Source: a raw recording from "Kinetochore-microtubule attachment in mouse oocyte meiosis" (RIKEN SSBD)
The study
The authors ask how the stability of kinetochore-microtubule attachments is controlled in space and time during meiosis I in mouse oocytes, looking at Aurora B/C kinase and PP2A phosphatase.

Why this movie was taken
It is one of several raw recordings, not chosen for what it shows, of oocytes expressing different PP2A regulatory subunits (B56, B55 or PR72) as fluorescent fusions, so that where each one goes can be compared. Here one live oocyte expresses B56 (identified by the folder name; isoform not given) fused to three mEGFPs, with H2B-mCherry marking chromosomes. No drug treatment is stated. Left: confocal fluorescence, B56 fusion green and chromosomes magenta, maximum projection of 17 planes 1.5 µm apart, so depth is lost and overlapping signals may lie at different heights. Right: transmitted light, middle plane only. The field is 30 µm (0.068 µm per pixel), so only part of the cell may be seen. 66 frames, about 15 min apart, 0 to 976 min; the stage at time 0 is not recorded. Four frames are missing and black. Whole-field jumps are probably microscope re-centring. Smoothed, gamma 0.8, fixed contrast for each channel; bleaching uncorrected, and a weak channel may show mostly background.

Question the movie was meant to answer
Where is the B56 fusion in the oocyte relative to the chromosomes, and does its distribution change over time?

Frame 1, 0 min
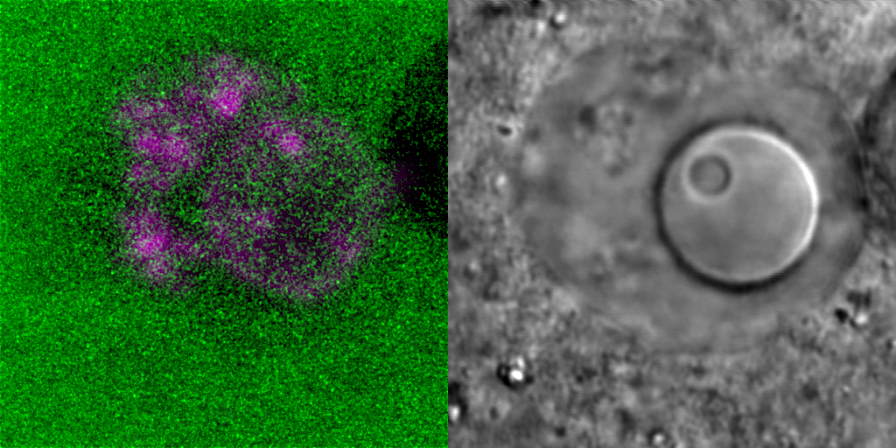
This mouse oocyte is still in prophase I arrest, with its nucleus, the germinal vesicle, intact. Transmitted light shows a smooth nucleus about 23 µm across amid granular cytoplasm, holding a roughly 10 µm nucleolus with a vacuole-like inclusion. H2B-mCherry marks diffuse chromatin with several denser clumps, some around or over the nucleolus, so individual bivalents cannot yet be resolved.

From other work, Cdk1 activation breaks down the nuclear envelope, chromosomes condense, and a spindle assembles without centrioles over several hours. Aurora B/C phosphorylates kinetochore proteins and destabilises microtubule attachments; PP2A opposes it, and B56 subunits can bring the phosphatase to kinetochores and centromeres through partners such as BubR1 and shugoshin. The movie asks whether the B56 fusion reaches these sites, and when.

For now B56-3mEGFP is mainly cytoplasmic: its signal is diffuse around the nucleus and weaker over it, with no clear foci on chromatin. The intact envelope probably limits entry of this large fusion. Since the projection overlays cytoplasm above and below, the weak signal over the nucleus does not prove a nuclear pool. The B56-poor area beside the nucleus bulges into the cytoplasm, the opposite curvature to a cell edge, so it is probably a sphere inside the oocyte, such as an injection oil droplet, and says nothing about how close the nucleus lies to the cortex.

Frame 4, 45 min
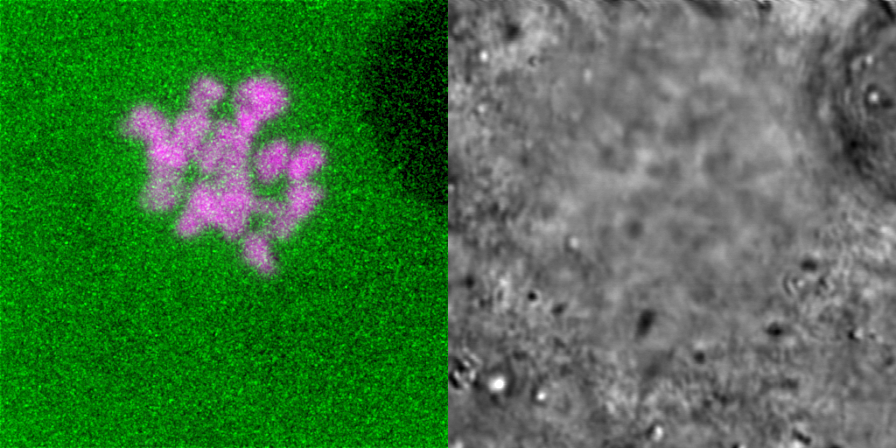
The oocyte has resumed meiosis: its nuclear envelope broke down between 15 and 30 min, presumably through rising Cdk1 activity. At 15 min the nucleus and nucleolus were still intact, though chromatin was already more clumped; by 30 min both had disappeared and the chromosomes had condensed and gathered into a cluster about 10 µm across. By 45 min this cluster has loosened into separate, thick bodies spread over about 13 µm, probably bivalents, though several overlap in projection. Growing microtubules probably push them apart as a spindle begins to assemble; the granule-poor zone around them fits this, but microtubules are unlabelled.

B56-3mEGFP now fills the former nuclear area, including gaps between chromosomes, at about its cytoplasmic level. This supports the envelope having kept it out. Some B56 signal overlaps the chromosomes, but without distinct kinetochore- or centromere-like foci, so the projection cannot separate weak binding from cytoplasm above or below. The overall dimming at 15 min reverses and says little about B56 abundance.

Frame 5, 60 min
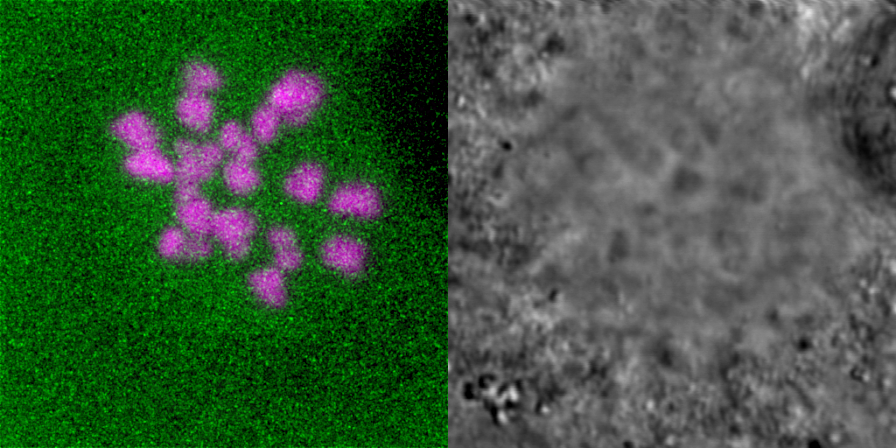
The bivalents are spreading further apart: the chromosome group widens from about 13 to 17-18 µm, and several bodies on the side facing the B56-poor sphere now stand alone. Many are compact and some look two-lobed, as expected of paired homologues, but overlaps still prevent a count of all 20. Outward spread with little change in body size suggests that individual chromosomes are being moved, not that chromatin is decondensing. In other mouse oocytes, chromosomes move to the surface of a growing microtubule ball before it becomes bipolar; that probably applies here. Bodies still seen near the centre could lie on its top or bottom. They show no spindle axis or belt yet, and the granule-poor zone persists around them.

B56-3mEGFP is still diffuse between the chromosomes, with no convincing kinetochore- or centromere-like foci. Its signal is dimmer overall, but transmitted light falls in the same frame, so this is probably an imaging change, not redistribution.

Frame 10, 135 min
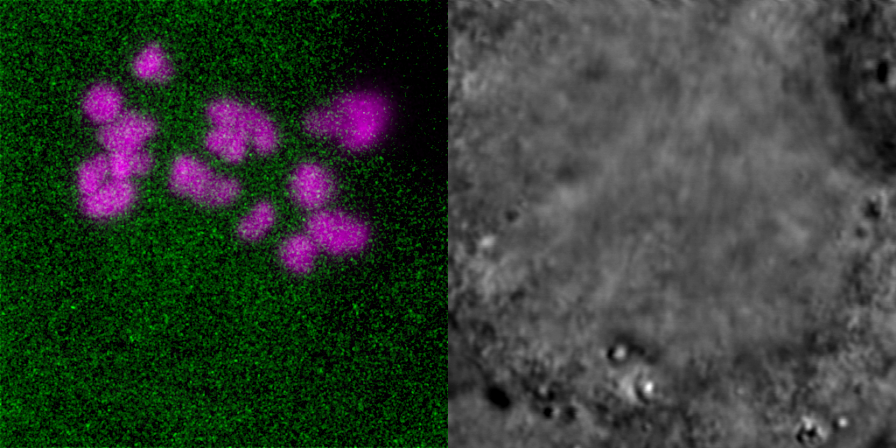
The chromosomes first finish being pushed outward, then begin to regroup. The group widens to about 23 by 20 µm by 90 min; by 135 min it is still about 21 µm long but only about 15 µm across, with bivalents gathered into loose clusters instead of standing alone. Individual bodies stay compact, so they are still being moved. A growing microtubule ball probably spread them, and its conversion toward a bipolar spindle may now be sliding them toward a belt. Faint streaks crossing the enlarged granule-poor zone fit microtubule bundles. The narrowing could also reflect rotation of the group in projection, and no aligned plate exists yet. One bivalent group next to the B56-poor sphere has become blurred, probably because it lies near the limit of the imaged depth or is seen through the sphere.

B56-3mEGFP remains diffuse, without reproducible foci on chromosomes. It dims clearly between 105 and 135 min while H2B stays bright, but transmitted light dims too and nothing is gained at chromosomes, so this is not evidence of recruitment.

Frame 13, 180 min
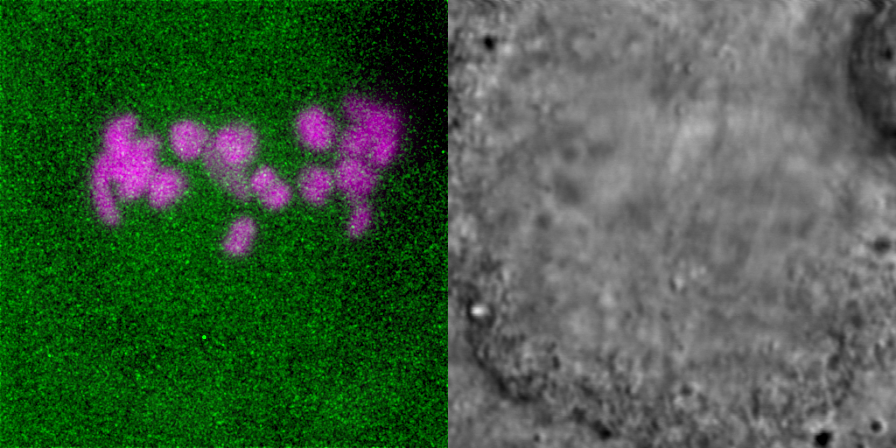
The oocyte is now gathering its bivalents into a belt, the step that normally precedes alignment on a metaphase plate. The chromosome group stays about 21 µm long but narrows from about 15 to 11 µm. Most of this happens between 150 and 165 min, as the lone bivalent on one flank joins its neighbours; another still lags on the opposite side. Dense clusters at both ends and sparser bodies between them are what a ring around a spindle equator would look like side-on, so a bipolar axis is probably emerging across the belt. Some bodies at the ends now look elongated along that axis, perhaps bivalents being pulled toward opposite poles, though overlap could produce this. Continued narrowing makes rotation alone a less likely explanation.

B56-3mEGFP recovers its brightness by 150 min, so the dip at 135 min was probably an imaging fluctuation, not protein loss. It remains diffuse, and the fine speckle over chromosomes does not form reproducible paired kinetochore- or centromere-like foci.

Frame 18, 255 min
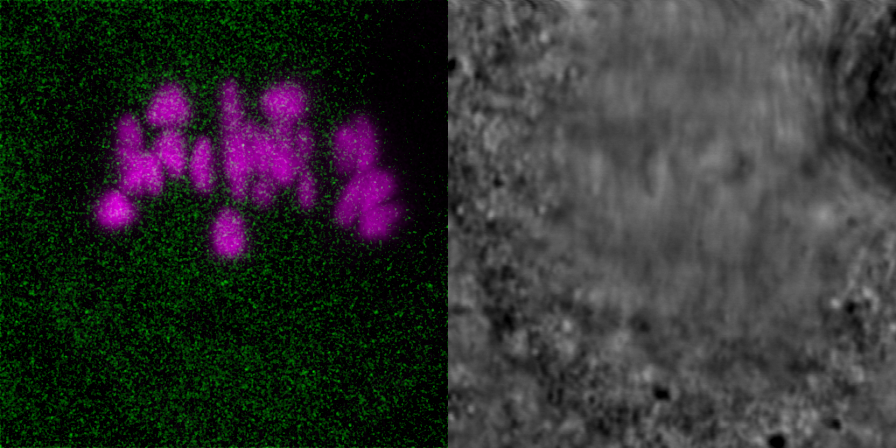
The spindle is now bipolar enough to pull bivalents along a clear axis, but alignment is still unstable. By 210 min, one bivalent lies about 10 µm from the belt toward one pole and two others lie toward the opposite pole. The outlying bivalents are then drawn back, and by 255 min none remains far out, although one still projects from the belt. Such excursions and returns fit kinetochores changing attachments under error correction, which Aurora B/C promotes in other work, but kinetochores and microtubules are unlabelled here. The lagging bivalent noted earlier was probably moving poleward, not late to join.

Several bodies become elongated along the axis, some as paired lobes joined by a thin bridge, as expected of bivalents stretched by opposing pulls. Parallel streaks across the granule-poor zone support this axis.

B56-3mEGFP rebounds at 240 min and dims sharply at 255 min, so this remains fluctuation. Isolated specks over chromosomes form no reproducible paired foci; kinetochore recruitment is still not shown.

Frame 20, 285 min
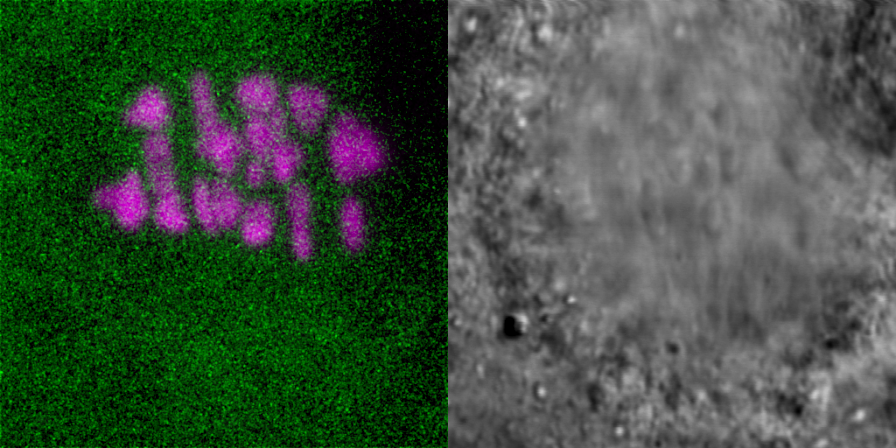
The bipolar spindle is still holding its bivalents in tension without settling them onto a plate. The belt stays about 20 µm across, but bodies become more dispersed along the spindle axis. By 270 min others have moved alongside the bivalent that projected alone, and by 285 min many bodies lie in two loose rows, with some between, over about 12-13 µm. This is probably continued attachment turnover, with bivalents tugged toward either pole. A ring-shaped belt tilting in projection could also produce two rows. It does not look like anaphase: some long bodies still reach between the rows, and no two chromosome masses move apart.

Several bodies are now narrow and 5-7 µm long along the axis, supporting opposing pulls on joined homologues, although the longest may be overlapping bivalents. Faint parallel streaks persist through the granule-poor zone.

B56-3mEGFP recovers by 285 min and again fills the gaps between chromosomes and the surrounding cytoplasm. The speckle over chromosomes rises with this diffuse signal but forms no paired foci, so recruitment remains unshown.

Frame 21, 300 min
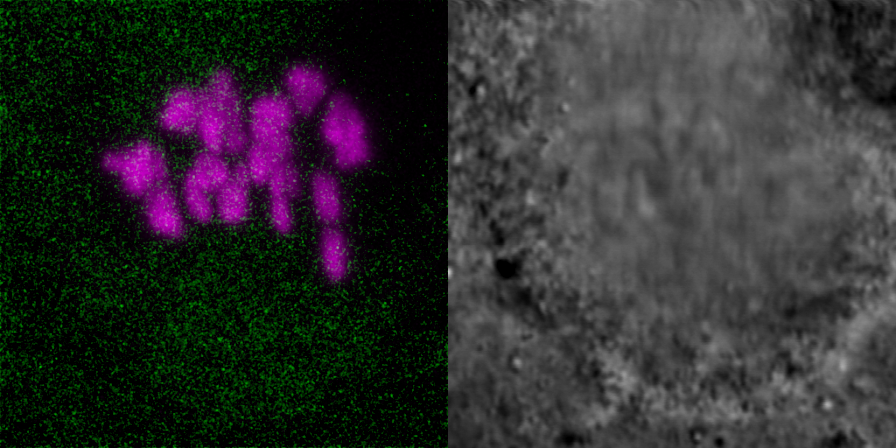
The oocyte keeps its homologues joined while the bivalents are rearranged between the poles. The two loose rows at 285 min have largely merged: bodies in the middle of the belt now touch or overlap across the former gap, spanning about 11 µm along the spindle axis, and the belt is about 18 µm across. This reversal strengthens the case against anaphase. At the end nearest the B56-poor sphere, two compact bodies now lie in line along the axis, the outer one about 4 µm from its partner and beyond the rest of the belt. They could be one strongly stretched bivalent or two separate bivalents; a 15 min gap does not settle which. Continued attachment turnover probably explains both the regrouping and this new outlier, though tilt may contribute.

B56-3mEGFP dims again, especially around the chromosomes, but transmitted light also darkens, so this need not be protein loss. The speckle over chromosomes still forms no paired foci.

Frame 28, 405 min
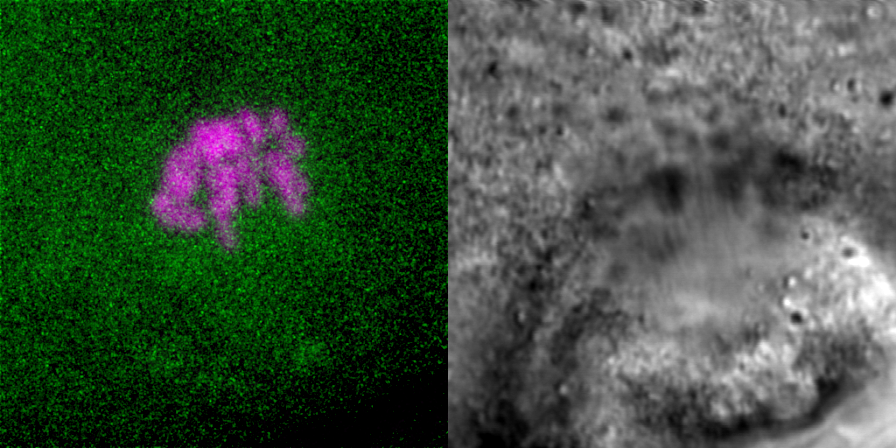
The oocyte has entered anaphase I, probably between 360 and 375 min. Until 360 min the bivalents still form a ragged belt, with outliers shifting poleward. At 375 min they have resolved into a lattice of smaller, more numerous bodies, most likely homologues coming apart and seen obliquely; tilt alone is less likely. By 390 min the group is a smaller mass, about 11 µm wide, with arms trailing one way, as when kinetochores lead. More H2B appears about 20 µm away, past the arms, probably homologues bound for a polar body. Parallel streaks run from the mass toward the oocyte edge, fitting a spindle midzone. The field jumped at 390 min, and by 405 min the second set is out of view. One body trailing at 390 min is drawn nearer by 405 min. No tight metaphase plate was recorded beforehand.

B56-3mEGFP stays diffuse over the chromosomes, without paired foci, and fluctuates. A faint fibrous patch lies between the two separating sets at 390 min and remains on that side at 405 min, where the spindle midzone would be. It may be B56 gathering on midzone microtubules, though no midzone marker is present.

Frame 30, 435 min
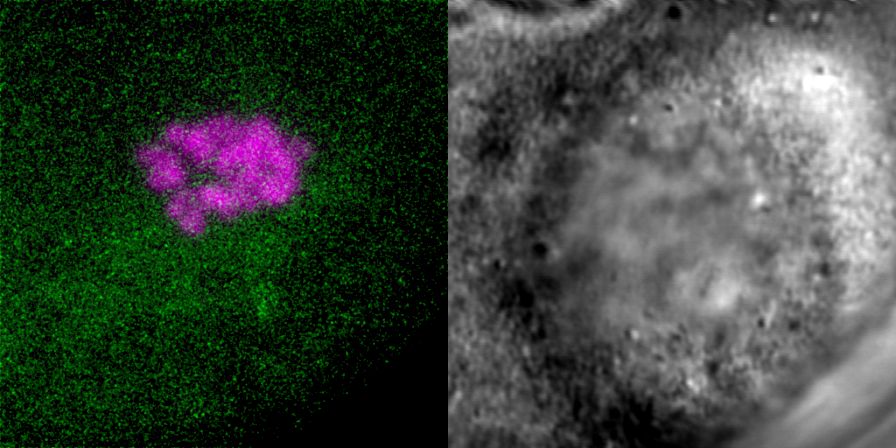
The oocyte's retained chromosome set is probably finishing anaphase I: the arms that trailed at 405 min are drawn in by 420 min, leaving a rounder, brighter mass with one faint body beside it, perhaps near the limit of the imaged depth. By 435 min the set is a lumpy cluster about 12 by 8 µm with a small gap, and H2B shows no sign of a nucleus re-forming. Mouse oocytes normally go straight into meiosis II without decondensing, but rotation could also produce this end-on look.

The parallel streaks of the presumed midzone are gone, which fits spindle disassembly or a shifted focal plane. No furrow or polar body can be identified.

B56-3mEGFP stays diffuse and dims again, without paired chromosomal foci. The faint patch persists and sharpens to about 2.4 by 1.5 µm, three times the cytoplasmic level, about 10 µm from the cluster's centre, down from about 12 µm at 420 min. In other mouse oocytes the midzone gathers into a compact midbody at this stage [PMC10654508], and the patch, arising between the separated sets, probably marks it.

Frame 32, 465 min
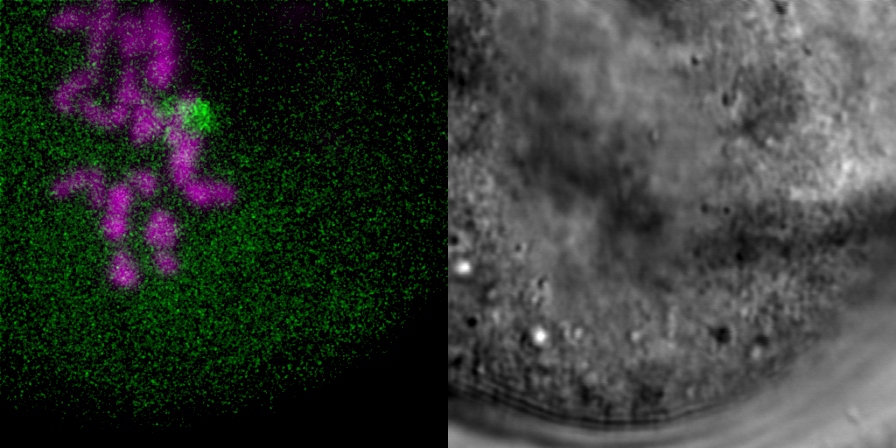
The chromosome set retained in the oocyte is probably re-entering prometaphase, now of meiosis II. The 12 by 8 µm cluster opens by 450 min into separate compact bodies over about 13 by 11 µm. By 465 min, rods and bent or linked bodies span at least 19 µm and leave the field. They remain condensed, with no interphase nucleus, and new microtubules probably push them apart, although spindle rotation may contribute. So wide a spread is surprising for one set after anaphase I: the second set may overlap in projection, or homologue separation may have been incomplete or misread. Chromosome counts cannot settle this, and the dark band entering from the cell edge is not a clear furrow.

B56-3mEGFP rises diffusely at 450 min and falls again. At 465 min it has one bright patch, about 2.5 by 2 µm and several times the cytoplasmic level, which abuts a chromosome group but sits largely beside it. It is probably the earlier patch, not visible at 450 min, now more compact. Two other B56 oocytes of this dataset form the same patch one to two hours after anaphase I, while two B55 oocytes show none, so a midbody is more likely than an autofluorescent inclusion. A single offset patch does not show kinetochore recruitment.

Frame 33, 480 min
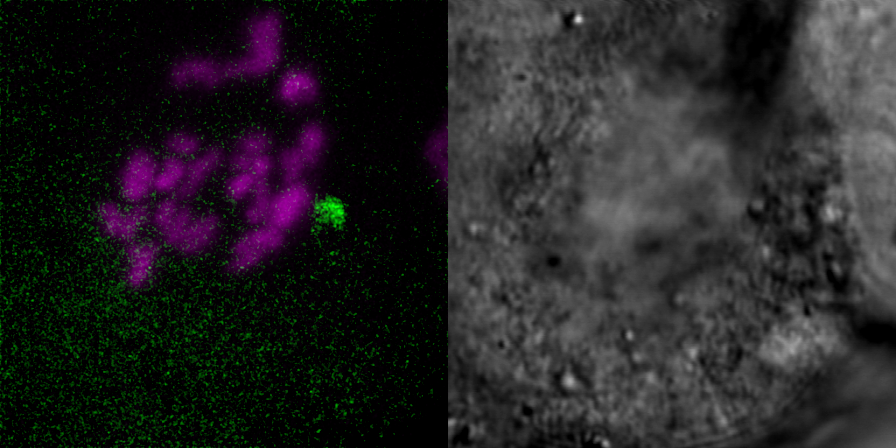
The oocyte's retained chromosomes are still condensed and are being spread apart around a new granule-poor zone, probably meiosis II prometaphase on a growing spindle. Short rods and two-lobed bodies, plausibly dyads, cover about 15 by 11 µm, and three more lie beyond a gap, making the whole spread about 19 µm long. No axis or plate has formed, and overlap still prevents a count.

A separate H2B signal now enters at the field edge, over a smooth rounded body set off from the granular cytoplasm. This is probably the first polar body with its chromosomes, which supports homologue separation and makes overlap of the two sets a less likely reason for the wide spread.

Diffuse B56-3mEGFP dims again, as does transmitted light, but the compact patch, about 2 µm across, stays bright. It now sits about 1 µm outside the chromosomes, on the side facing the presumed polar body. That position supports a midbody, though an aggregate remains possible. The chromosomes themselves show no paired B56 foci.

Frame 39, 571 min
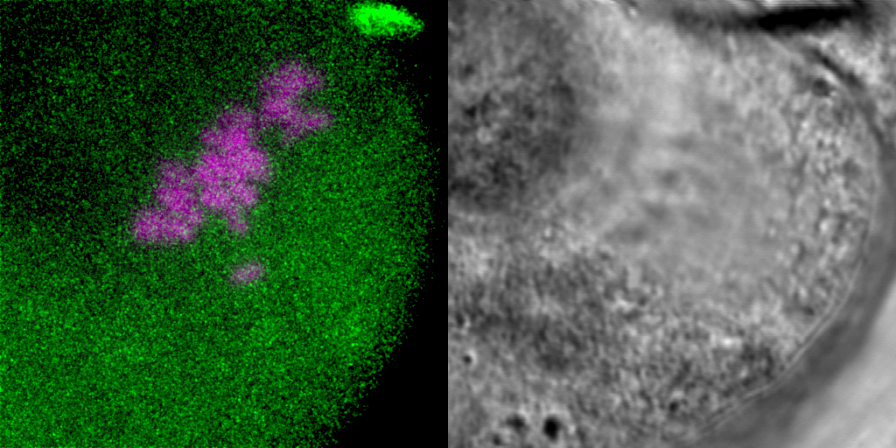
The oocyte is probably moving through prometaphase II, gathering its scattered dyads into a metaphase plate. The chromosomes are most spread at 496 min, then draw together from 511 min, and by 571 min form a belt about 17-18 µm long and only 5-6 µm across. Rotation to an edge-on view may contribute. One small body lies about 6 µm off the belt, and others stood apart at 511 and 526 min, so alignment is incomplete. The spindle presumably lies across the belt in the granule-poor zone.

The compact B56 patch moves away from the chromosomes and stays at the dark cleft where the oocyte meets the presumed polar body, now elongated to at least 4 µm as it leaves the field. In other mouse oocytes the midbody protein MKLP1 stays in this place, between egg and polar body, once the meiosis II spindle forms [PMC10654508], so a midbody remnant enriched in B56 is the likely reading.

Diffuse B56-3mEGFP rises strongly at 556 and 571 min, but transmitted light brightens too, so much of this is probably an imaging change. The patch is already at the limit of the display, so whether it brightens cannot be judged. Signal over chromosomes rises too, without paired foci.

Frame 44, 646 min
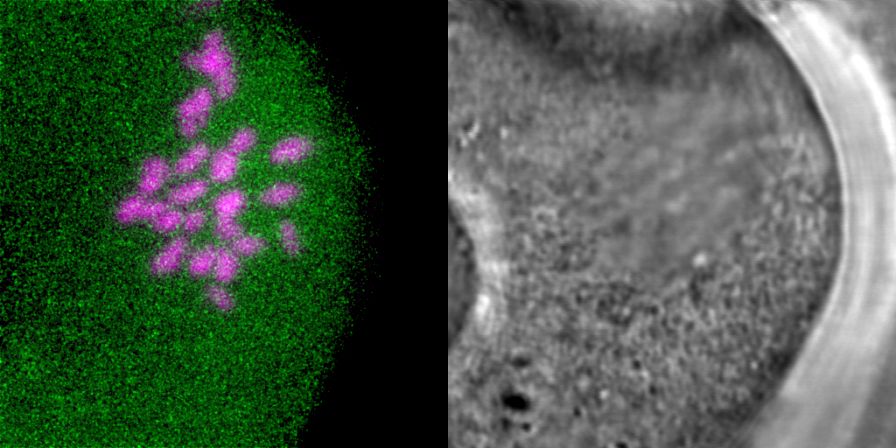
The oocyte does not hold its presumed meiosis II chromosomes on a plate. They stay in a belt until 601 min, though outlying bodies appear on both sides, then open into a ring-like group by 616 min and separate into individual bodies by 631 min. At 646 min they span about 13 µm along the spindle axis. Many are ovals about 2-3 µm long, lying roughly parallel to the streaks that cross the granule-poor zone. Both tilt together between 631 and 646 min, which suggests that microtubules pull on the chromosomes and that the spindle turns. Tilt may exaggerate the dispersal. Two segregating groups do not form, so this is not anaphase II; unstable attachments are a likely explanation. Roughly 20 bodies, shorter than the earlier stretched bivalents, fit dyads, but overlap and the field edge prevent an exact count.

B56-3mEGFP dims sharply at 601 min, then partly recovers. It stays diffuse, with speckle over chromosomes but no paired foci. The presumed midbody patch is no longer seen, perhaps because it left the field.

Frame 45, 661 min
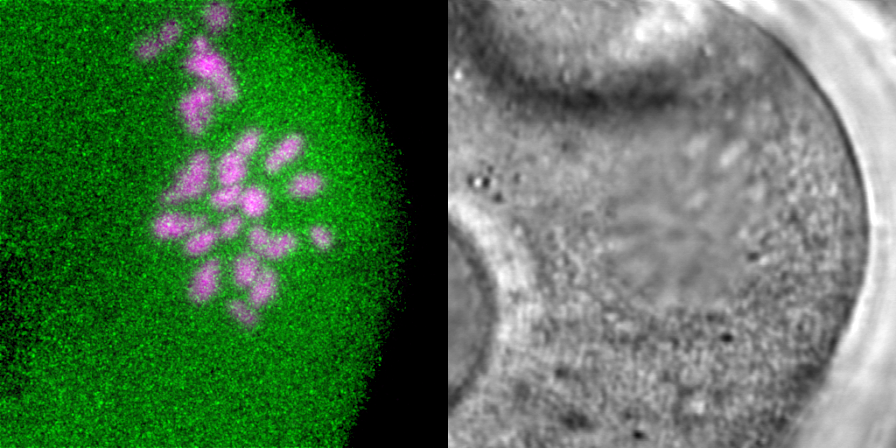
The oocyte's retained dyads remain condensed, individualised and unaligned, and they now form a loose rosette about 12 by 13 µm across. Many rods point outward from its middle, and the streaks in the granule-poor zone, parallel at 646 min, now fan out from a centre beneath the chromosomes. The spindle has probably turned toward the viewer, so the plate is seen nearly end-on. Part of the earlier dispersal may then have been tilt, which weakens my case for unstable attachments. A monopolar or poorly focused spindle would look similar.

The presumed polar body now bulges into view, and several upper H2B bodies overlie it or its dark boundary. They shifted about 2 µm relative to the main group, so most are probably polar body chromosomes; roughly 17-20 bodies remain in the rosette, still fitting dyads.

B56-3mEGFP brightens throughout the cytoplasm, another fluctuation in level, without paired foci on the chromosomes.

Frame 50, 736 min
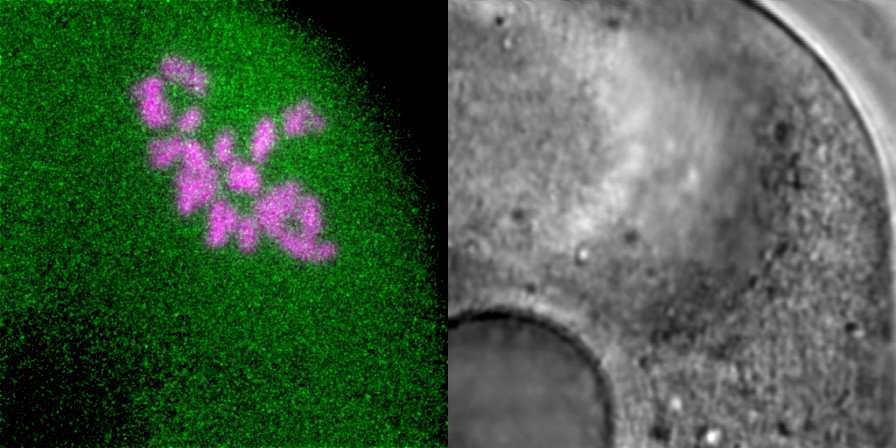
The oocyte is probably drawing its dyads back into a metaphase II belt on a spindle turned side-on again. By 691 min the rods and the streaks in the granule-poor zone run parallel, so the fan at 661 min was probably a bipolar spindle seen near end-on, not a monopolar one. The rods close up from 706 min, and by 736 min they form a belt about 17 µm long, roughly across that axis. A straggler at one end rejoins it, but another body remains about 5 µm off, so alignment is incomplete.

The group I assigned to the polar body clusters at 706 min, touches the main set by 721 min and becomes one end of the belt. That weakens the assignment: it may be dyads joining the plate, although the rounded granular body now overlies this region and projection could merge separate sets.

B56-3mEGFP dims from 706 min. It stays diffuse, without paired foci, and is weak over the smooth round body, perhaps a vacuole or injection oil droplet.

